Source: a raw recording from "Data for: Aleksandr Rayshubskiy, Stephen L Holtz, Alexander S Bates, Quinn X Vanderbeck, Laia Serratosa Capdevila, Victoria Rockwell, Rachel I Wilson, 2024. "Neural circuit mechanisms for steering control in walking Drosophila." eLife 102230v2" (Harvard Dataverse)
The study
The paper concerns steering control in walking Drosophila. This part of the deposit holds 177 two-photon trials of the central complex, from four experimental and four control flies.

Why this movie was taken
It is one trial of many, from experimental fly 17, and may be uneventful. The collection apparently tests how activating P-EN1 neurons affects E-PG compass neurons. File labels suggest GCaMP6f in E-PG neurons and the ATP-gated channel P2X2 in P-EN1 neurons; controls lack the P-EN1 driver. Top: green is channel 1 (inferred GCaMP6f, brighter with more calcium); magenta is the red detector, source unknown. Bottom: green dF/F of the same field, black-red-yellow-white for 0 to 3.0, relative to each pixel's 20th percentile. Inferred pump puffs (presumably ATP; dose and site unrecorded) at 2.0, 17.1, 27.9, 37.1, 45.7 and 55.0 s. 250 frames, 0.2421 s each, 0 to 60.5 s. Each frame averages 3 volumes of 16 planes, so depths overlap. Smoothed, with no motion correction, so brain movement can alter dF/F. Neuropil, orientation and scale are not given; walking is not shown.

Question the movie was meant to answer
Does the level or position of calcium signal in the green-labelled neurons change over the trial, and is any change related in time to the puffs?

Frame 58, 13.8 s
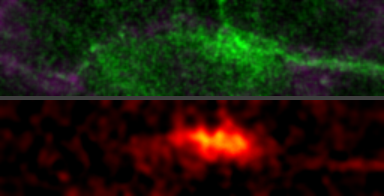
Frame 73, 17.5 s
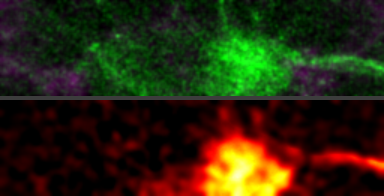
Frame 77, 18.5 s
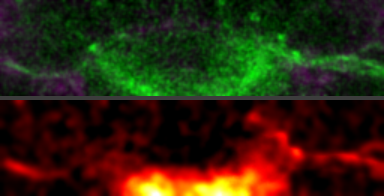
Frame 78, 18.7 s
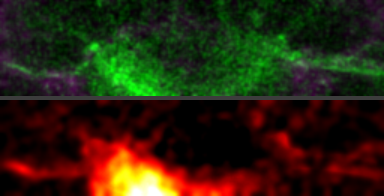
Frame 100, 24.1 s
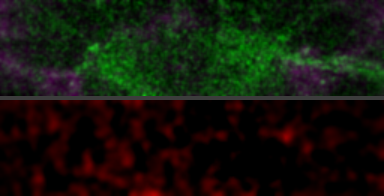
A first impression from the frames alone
After silence or displacement, the bump re-forms at nearly the same home position. Seen: E-PG activity nearly vanishes and then returns around the crest or upper flank (near 7.8, 13.8, 17.0, 51.5 and 55.2 s). It also reappears there at 27.7 and 45.7 s after the last clear bump was on the opposite flank. Inference: position information outlasts detectable E-PG firing, perhaps because visual or ring-neuron input marks a stable heading, because firing persists below detection, or because these wedges ignite most easily. If E-PG activity were the only memory, a silent compass should restart at unpredictable places.

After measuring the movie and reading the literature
Compass signal often, not always, relights at one spot
After dim periods the fly's compass signal relit at one favourite spot in 6 of 10 cases, but never directly there in the two puff-free cases where it had last been elsewhere, so this movie does not show a memory that outlasts the cells' activity.

E-PG neurons form the fly's compass: a bump of activity on a ring marks heading. The first reader proposed that the bump goes silent and re-forms at one home position, so position memory must outlast E-PG firing. The tests that would decide this cannot be run: heading, walking and visual cue are not shown, and the lower ring is cropped.

What can be counted is mixed. In this movie 6 of 10 gaps end with the bump at the upper right. Five of the 10 endings fall within half a second of a puff. Among the five puff-free endings, three start at home, and in all three the bump was last at home. The two that followed displacement did not restart there: one began at lower right and travelled home within about half a second, the other began on the left. So this movie contains no clear direct return home from silence.

Silence itself is uncertain. In gaps at home, residual home activity exceeds the opposite side in five of five with a low baseline but four of five with a higher one, and most gaps are very short. Suppression of home during displacement may lower its floor. The long gap after the 17.1 s displacement is firmer: residual activity, and the first rise at 26.6-27.1 s, lie at the displaced side.

Other movies cut both ways. Across flies 17 and 23, 4 of 12 displaced, puff-free restarts go directly to upper right, including one near-silent gap in fly 23 trial 14. My own simpler rule, that the bump relights where it last was, holds in 6 of 10 gaps here but only 11 of 28 elsewhere. Control fly 01 and no-puff fly 19 also favour one sector (8 of 10, 5 of 5), so a favoured restart place does not need P-EN1 stimulation.

The best explanation (about 0.65) is an ordinary bump of varying strength that is displaced by P-EN1 stimulation and often carried back to a usual heading by turns; the turns and walking state are inferred. The source paper, the nearest known work, reports return to the initial location in 40% of trials. It also says the bump tended to jump to the same place and that puffs were manually timed for large jumps, which selects bump positions before puffs. It discards fading trials. Another paper states that the bump holds position when the fly is still.

Depth averaging, smoothing and cropping could produce both apparent silence and apparent direct restart. What is left as new is a small, mixed set of restart counts, with about 0.07 for a memory outside E-PG firing.

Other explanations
1. Position stored outside E-PG firing (ring-neuron or visual anchor) restores the bump. For: 4 of 12 displaced puff-free restarts go straight to upper right, including the near-silent 22.3-28.1 s gap in fly 23 trial 14. Against: 8 of 12 do not; main movie 0 of 2; heading unknown and lower ring cropped, so travel could be missed. About 0.08. The paper's stored downstream goal, which steers the fly back, is a different claim.

2. Favoured wedges ignite most easily, or expression or viewing favours them. For: a favoured sector also in control fly 01 (8 of 10) and no-puff fly 19 (5 of 5); brighter right side in fly 17. Against: restarts elsewhere in 4 of 10 here. About 0.2; these sectors may simply reflect where the bump usually sits.

3. The puff ignites home first. For: the 45.5 and 54.96 s rises share the puff frame within timing error. Against: rises at 16.7-16.95 and 27.1-27.6 s precede puffs; puffs at 37.1 s and in trial 07 at 49.2 s give no strong home ignition. About 0.1 for those two events.

4. Artefact. Lateral motion mostly sub-pixel (largest 1.7 px) and about 10% decline do not make the bumps; side neurites brighten with the matching flank. Below 0.05 for bumps; likely for apparent silence.

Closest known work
Nearest: PMC12279373 (opened), the source. Same: return of the bump to its initial position after P-EN1 stimulation, by compensatory turning. Differs: fading trials excluded. Left as new: only the restart counts after dim gaps, which are mixed.

PMC12321575 (passages opened): states the bump has a stable position when the fly is not moving, storing working memory. Differs: no gaps after P-EN1 puffs.

PMC5440168 (passages opened): E-PG bump amplitude varies with turning velocity; the P-EN/E-PG loop sustains it; it shrinks but does not disappear with P-ENs blocked. Differs: no restart analysis.

PMC10881393 (passages opened): after 90-degree virtual rotations flies typically turn back to the earlier heading. Differs: visual displacement.

Green et al. 2019, cited by the source for jumps and compensatory turns: not found, not opened.

PMC12714015: abstract only; goal angle kept for days to weeks.

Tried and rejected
- 'The bump dims rather than vanishes': narrowed. It depends on baseline (4 of 5 home gaps with the higher one), most gaps are only 1-5 usable frames, and fly 23 trial 14 has a gap with no clear residual.
- 'It relights where it last was': 6 of 10 here, 11 of 28 in the other usable movies; not kept as a rule.
- Gap scoring is method-dependent: a check gives 9 gaps, a check gives 10; a single threshold missed the weak home rise at 27.4-27.6 s. Edge wedges at the crop are small and noisy.
- Neurites as a readout of the cropped ring: the thin top process is too noisy in gaps (about 0.12).
- Puff ignites home: not favoured.
- Fly 23 trial 24: threshold at noise, so its scored restarts are not counted.
- Eight searches found no study of bump fading and restart; that does not show absence from print.
- Projection: each frame averages 3 volumes of 16 overlapping planes, smoothed and cropped; ring parts at different depths can merge and lower-ring activity is lost, so this can create apparent silence and apparent direct restart. Axial motion was not testable.

